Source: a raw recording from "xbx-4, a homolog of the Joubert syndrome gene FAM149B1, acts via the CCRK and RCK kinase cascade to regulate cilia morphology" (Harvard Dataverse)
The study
The authors examine XBX-4, the worm homolog of the Joubert syndrome protein FAM149B1, by filming GFP-tagged protein in sensory cilia of live wild-type animals and dyf-18 mutants (DYF-18 is the worm CCRK kinase).

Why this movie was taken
It is one of many recordings of amphid, phasmid and AWA cilia collected for kymographs and particle velocities. All deposited recordings are included, also those filed as not moving or discarded, so movement should not be assumed. This one shows the tail of a wild-type worm at the phasmid cilia. Grey is XBX-4::GFP, from the xbx-4 promoter (promoter and tag order inferred from the file name); dendrites and autofluorescence may also appear. No structure is labelled. Single plane, one channel (488 nm), 512 x 512 px, 0.133 µm per pixel; 203 frames, 0.301 s apart, 0 to 60.8 s. No stimulus is recorded; age, immobilisation and body orientation are unknown. Smoothed, fixed contrast, gamma 0.56: the brightest spots may clip. No bleach correction. The stack was probably motion-aligned, so shifting black borders and whole-image jumps or rotations can be artefacts.

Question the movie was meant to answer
How is XBX-4::GFP distributed in wild-type phasmid cilia, and does any of the signal move along them, and if so in which direction and how fast?

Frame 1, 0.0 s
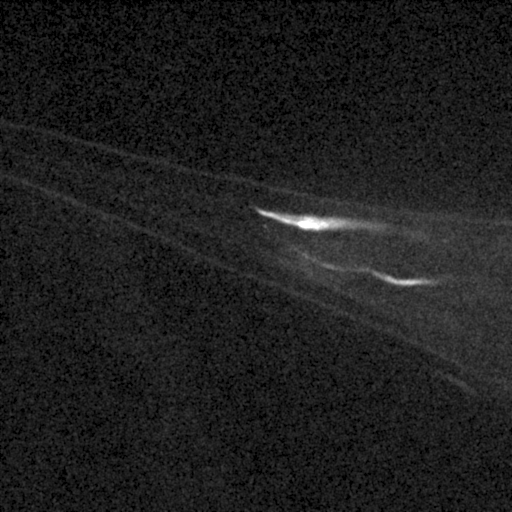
The phasmids are paired chemosensory organs in the worm's tail. On each side, the PHA and PHB neurons send dendrites toward the tail tip, each ending in a slender cilium of roughly 8 µm. In such cilia, other work shows kinesin-II and OSM-3 hauling IFT trains outward at about 0.7 µm/s along the middle segment and faster beyond it, while dynein-2 brings them back. CCRK-type kinases such as DYF-18 help control this traffic and cilium length. The movie asks whether XBX-4 rides those trains, stays at the base, or fills the cilium.

The tail tapers between two faint cuticle outlines, so the ciliary tips should point toward the narrow end. XBX-4::GFP marks two separate processes, perhaps the left and right phasmids. In the brighter one it peaks in a swelling, probably the ciliary base region, and continues about 7 µm tailward in a thin process of plausible ciliary length; the diffuse signal on the body side is probably distal dendrite. The peak may be clipped, hiding its internal differences. The second process is brightest toward the body and dims tailward over some 20 µm, too long for one cilium, so its base is uncertain. XBX-4 is therefore enriched here but uneven; one frame cannot show transport.

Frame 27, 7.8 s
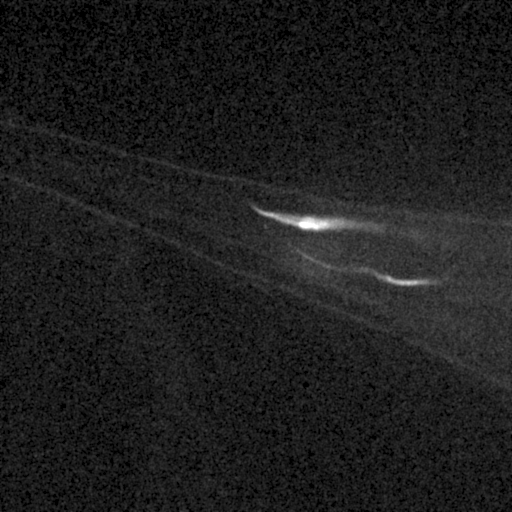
XBX-4 keeps its overall distribution over these eight seconds, but not its amount. In the brighter process it stays concentrated in the presumed ciliary base swelling, with the dimmer cilium tailward and the diffuse dendritic signal behind it, while the middle of the cilium loses roughly a fifth of its signal and the dendrite a little over a tenth. Clipping hides any similar loss in the swelling. The second process's bright stretch does not dim, so bleaching alone would have to act unevenly; a slow focus change probably contributes. An anchored base pool, or entry balanced by exit, would both keep this pattern.

At the published middle-segment speed of about 0.75 µm/s (PMC3112216), a train could cover nearly 6 µm in this time, yet fluctuations along the cilium show no consistent direction so far. That does not exclude IFT, because weak trains are hard to see against the continuous signal. The brighter cilium's visible tip reaches farther tailward, from about 6.4 to 6.8 µm beyond the swelling, but changing focus or tail tilt is more likely than growth at that rate. The second process's faint extension already carries a slightly brighter site about 10–11 µm from the bright stretch.

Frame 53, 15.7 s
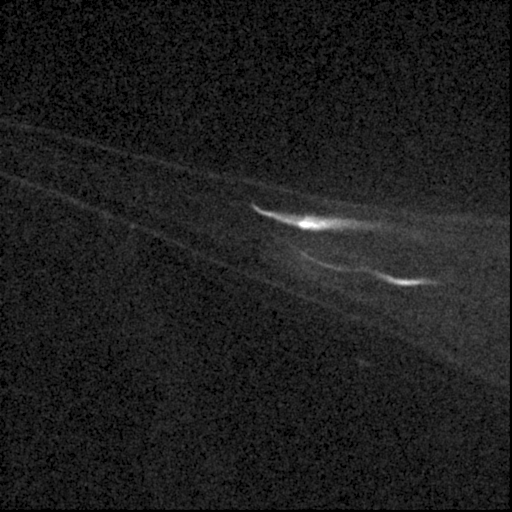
The brighter cilium now shows the first sign that some XBX-4 travels. A weak packet leaves the base region at about 7–8 s and moves tailward through the cilium at roughly 0.7–0.8 µm/s, nearing the tip at about 13–14 s. Fluctuations along the cilium shift the same way over this interval, with no matching headward shift. The speed fits the published anterograde rate in middle segments, about 0.75 µm/s (PMC3112216), where kinesin-II and OSM-3 work together, so IFT carrying XBX-4 is the likely explanation. The packet is a small ripple on a continuous signal, and it could be several trains close together or one of the overlapping PHA and PHB cilia.

Most XBX-4 keeps its place: highest in the presumed ciliary base swelling, lower along the cilium and diffuse in the distal dendrite. The cilium's visible reach holds at about 6.8 µm, so the earlier tip change did not continue, which favours focus or tilt over growth. The cilium and dendrite keep dimming.

In the second process, the bright stretch and its long, faint extension persist, so this unevenness is not a passing train. Besides the opposite phasmid, PQR, another ciliated tail neuron, is a possible but untested identity.

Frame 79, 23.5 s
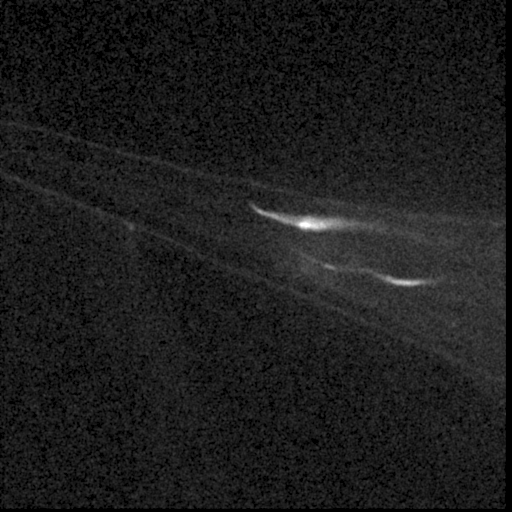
XBX-4 remains concentrated in the presumed ciliary base swelling of the brighter process, with the cilium's visible reach unchanged at about 6.8 µm. The cilium's middle is down to about 60% of its starting signal and the swelling also looks dimmer, although it is still partly clipped. Fluctuations along the cilium show no clear direction in this interval, so XBX-4 transport was either too weak to stand out or sparse.

In the second process, a compact XBX-4 brightening stands out on the faint tailward extension about 10–11 µm from the bright stretch. It is clear from about 20 s, dims for a few frames near 22.3 s and is strongest at 23.5 s. Its position stays within about a quarter of a micrometre over those 3 s, whereas a train at 0.7 µm/s would move about 2 µm. The same site was slightly brighter than its surroundings from the start. A stationary cluster, or a bend in the process passing in and out of focus, is therefore likelier than IFT cargo.

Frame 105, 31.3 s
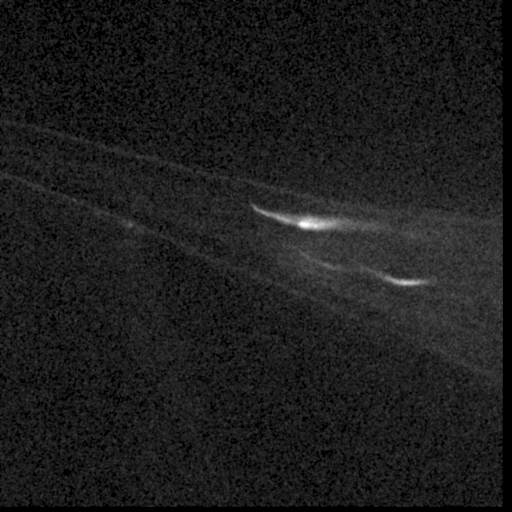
XBX-4 again shows a tailward drift in the brighter cilium. Fluctuations shift from base toward tip at about 0.6–0.7 µm/s in this interval, and a packet near the base at 29–30 s has reached about the middle of the cilium by 31 s. No matching headward shift appears. This repeats the earlier direction and speed, so XBX-4 riding anterograde IFT is now the better reading, although each packet is faint.

Most XBX-4 still sits in the presumed ciliary base swelling, where the signal has fallen by at least a fifth since the start; clipping understates that loss. The middle of the cilium and the distal dendrite are down by over 40%, and the second process's bright stretch by about an eighth. Bleaching probably explains much of this, but the unequal losses also suggest a focus change.

The compact spot in the second process does not develop into a moving train. It flickers but stays near 10.5–11 µm from the bright stretch until about 27 s, fades for some 4 s, then returns at the same site around 31 s. A stationary cluster or bend going in and out of focus explains this better than processive transport. The signal is weakest between the bright stretch and the extension, but a faint link persists.

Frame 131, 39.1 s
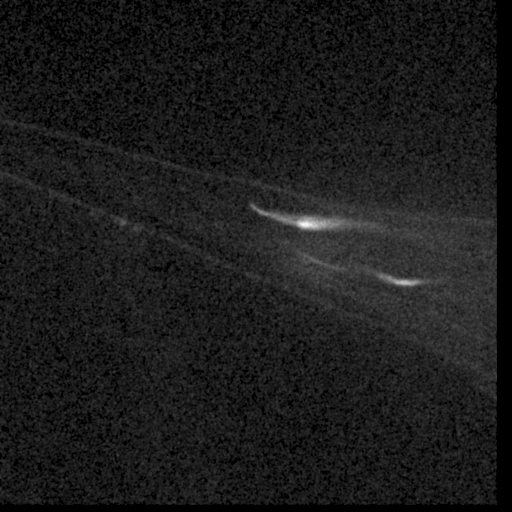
XBX-4 that left the base region near 29 s is probably what now continues through the outer half of the brighter cilium, nearing its tip at about 35 s. That is roughly 0.7–0.8 µm/s tailward, and the rest of the interval's fluctuations also shift tailward, perhaps somewhat faster. The steady pool still dominates, highest in the presumed base swelling, so a retained or exchanging base pool feeding weak IFT-associated traffic fits best.

The tip is changing relative to the rest. The cilium's visible reach grows from about 7.0 to 7.3 µm beyond the swelling, and the tip region keeps its brightness while the middle of the cilium falls to about 43% of its starting signal. The tip tilting into focus is more likely than growth; delivery or retention of XBX-4 there remains possible.

In the second process, the compact spot is visible again from about 31 to 34 s at its usual site, then fades. The faint bridge between bright stretch and extension varies only within noise, which favours one continuous process over two overlapping ones. The bright stretch stays put and spans roughly 5.5–7 µm, longer than expected for a compact ciliary base, so it could be a cilium or part of a dendrite.

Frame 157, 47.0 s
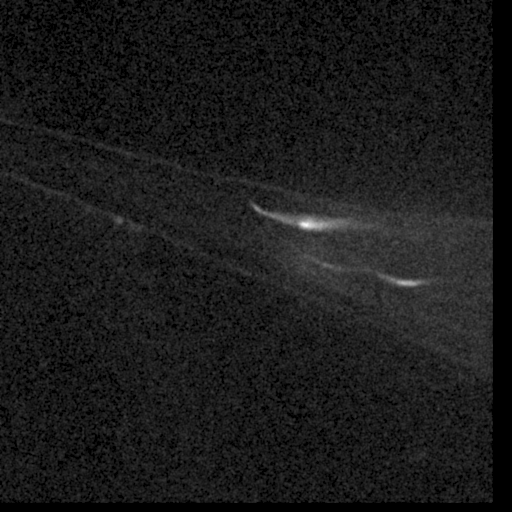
XBX-4 still peaks in the presumed ciliary base swelling of the brighter process, although the signal there is down to about 60% of its starting level and the middle of the cilium to little more than a third. Fluctuations along the cilium again lean tailward, at about 0.9 µm/s, but only marginally above noise. The tip behaves differently: its signal has not fallen, and the visible reach is now about 7.6 µm beyond the swelling. Since most of the cilium is dimming, the tip is either bending into focus or gaining XBX-4; growth at this rate is unlikely.

In the second process, a thin XBX-4 thread still joins the bright stretch to the tailward extension, as it has throughout, though single frames can lose it in noise. This favours one continuous process over two overlapping ones, without proving it.

The local brightening on the extension is again clear between about 42 and 47 s. It stays roughly 10.5–11 µm from the bright stretch, where it appeared earlier, and shifts far less than a train at 0.7 µm/s would. It is therefore probably a stationary XBX-4 cluster, or a bend in the process intermittently in focus, rather than IFT cargo.

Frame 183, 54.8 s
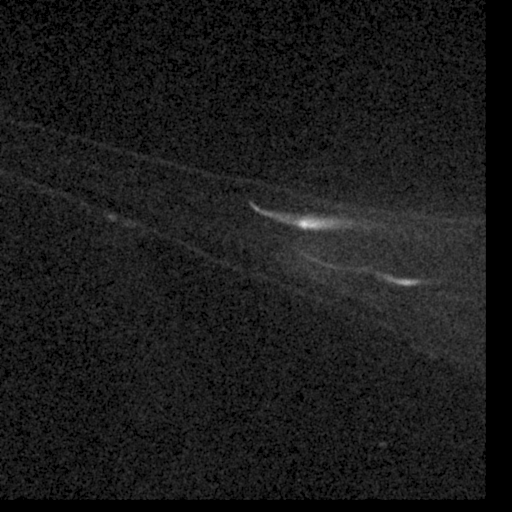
XBX-4 remains highest in the presumed ciliary base swelling, but only about half of the starting signal is left there and about a third in the middle of the cilium and the dendrite. The tip is the exception, staying close to its starting brightness, while the cilium's visible reach holds near 7.5 µm. A tip now better in focus would explain this most simply. No directional shift rises above noise in this interval. With so little signal left in the cilium, that says little about whether XBX-4 transport has stopped.

In the second process, the faint brightening on the tailward extension is visible again, for example at 50.9 and 52.1 s, about 10–11 µm from the bright stretch. At the published 0.7 µm/s a train would move about 0.8 µm between those frames, yet it shows no clear displacement. By 54.8 s it has smoothed into a thin thread reaching the bright stretch. Recurrence in one place supports a stationary XBX-4 cluster or bend, probably drifting in and out of focus. The connecting thread stays faint but present, which again fits one undulating process.

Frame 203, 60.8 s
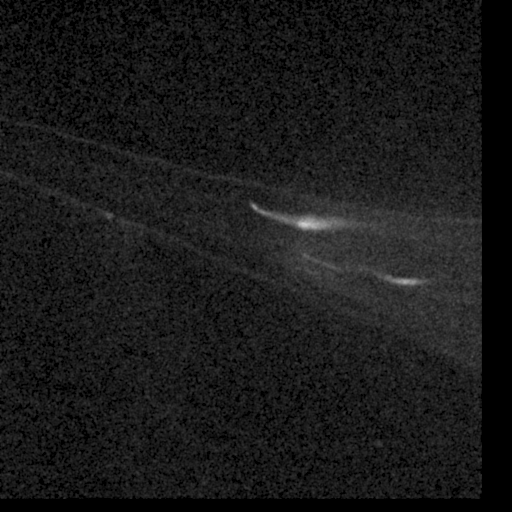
XBX-4 ends the minute still highest in the presumed ciliary base swelling, but with a flatter, dimmer pattern than it began with. The swelling has about half its starting signal and the middle of the cilium and the dendrite about a third, whereas the tip is as bright as at first and now matches or exceeds the mid-cilium. The visible reach has grown to about 7.7 µm, from 6.4 µm at the start. Bleaching plus a tip bending into focus is the simplest reading; XBX-4 retention at the tip is a possible alternative.

On the second process's extension, a faint XBX-4 brightening is visible again at 57.8 and 58.7 s, about 10–11 µm from the bright stretch. Its return to one site through the whole minute fits a stationary cluster or bend better than a travelling train. The connecting thread is faint but still present, favouring one process.

For the movie's question, XBX-4 is base-enriched with signal along the whole cilium, and part of the ciliary signal moved tailward at about 0.7 µm/s earlier in the minute, consistent with anterograde IFT. No movement is resolved in these last seconds, when the signal is weakest, and no headward movement was found.

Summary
Phasmid neurons extend dendrites toward the tail tip, each ending in a sensory cilium. In other work, kinesin-II, OSM-3 and dynein-2 build and maintain such cilia by IFT, and CCRK-type kinases tune that traffic. From 0 to 60.8 s, XBX-4 in the brighter process stayed highest in a swelling that is probably the ciliary base, lower along about 6.5–8 µm of cilium, and diffuse in the presumed distal dendrite. On top of this pool, weak XBX-4 packets moved tailward through the cilium at about 0.7 µm/s during roughly the first 40 s.

The amount of signal fell. By the end the swelling had lost about half, and the middle of the cilium and the dendrite about two thirds, while the tip hardly dimmed; bleaching combined with a changing focus is likely. The second process kept its bright body-side stretch, joined by a faint thread to a tailward extension. A spot on that extension was present on and off throughout, always 10–11 µm from the bright stretch, so it is probably not a train.

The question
Distribution is fairly clear: XBX-4 is concentrated at the presumed ciliary base, with weaker signal along the cilium and in the dendrite. Clipping during the first half-minute prevents a reliable early base-to-cilium ratio, and the base is assigned without a marker.

Some of the signal does move. In the brighter cilium, fluctuations shift from base to tip at about 0.7 µm/s (plausible range 0.65–1.0), most clearly at 8–16 s and 23–39 s; two packets could be followed nearly the length of the cilium, from about 7 and 29 s. The dendrite and the background beside the cilium show no such shift, and two cilia in another wild-type recording show the same direction at about 0.9 µm/s. The speed fits published anterograde IFT in middle segments, about 0.75 µm/s (PMC3112216), so XBX-4 probably travels with IFT trains, although no IFT marker was imaged. Headward movement, which dynein-2 would drive, was not detected, but packets much weaker than a tenth of the local signal would be missed. After about 47 s the cilium is too dim to tell. What fraction of XBX-4 moves remains unknown.

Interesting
1. XBX-4 at the tip of the brighter cilium keeps its starting brightness while the middle falls to about a third, and the visible end creeps from about 6.4 to 7.7 µm beyond the swelling as the cilium looks more hooked. Tip tilting into focus is likeliest; anterograde delivery with tip retention is possible. Confidence in enrichment is low. A z-stack with a uniform ciliary membrane marker would test it.

2. The second process carries XBX-4 over about 20 µm, with a lasting bright stretch and a fixed spot 10–11 µm away. It could be the opposite phasmid's dendrite plus cilium, overlapping processes, or PQR; the persistent faint link favours one process. The uneven signal is certain; its identity and a true cluster are not. Cell-specific markers, a transition-zone marker and z-stacks would help.

3. XBX-4 signal is lost unevenly: the mid-cilium and dendrite fade together by about two thirds, the swelling by half, and the second process's bright stretch by about 40%, starting later. A base pool that refills could contribute, but focus, bleaching and clipping make this a guess. Separate FRAP of dendrite, base and cilium, with unclipped exposure, would compare exchange.

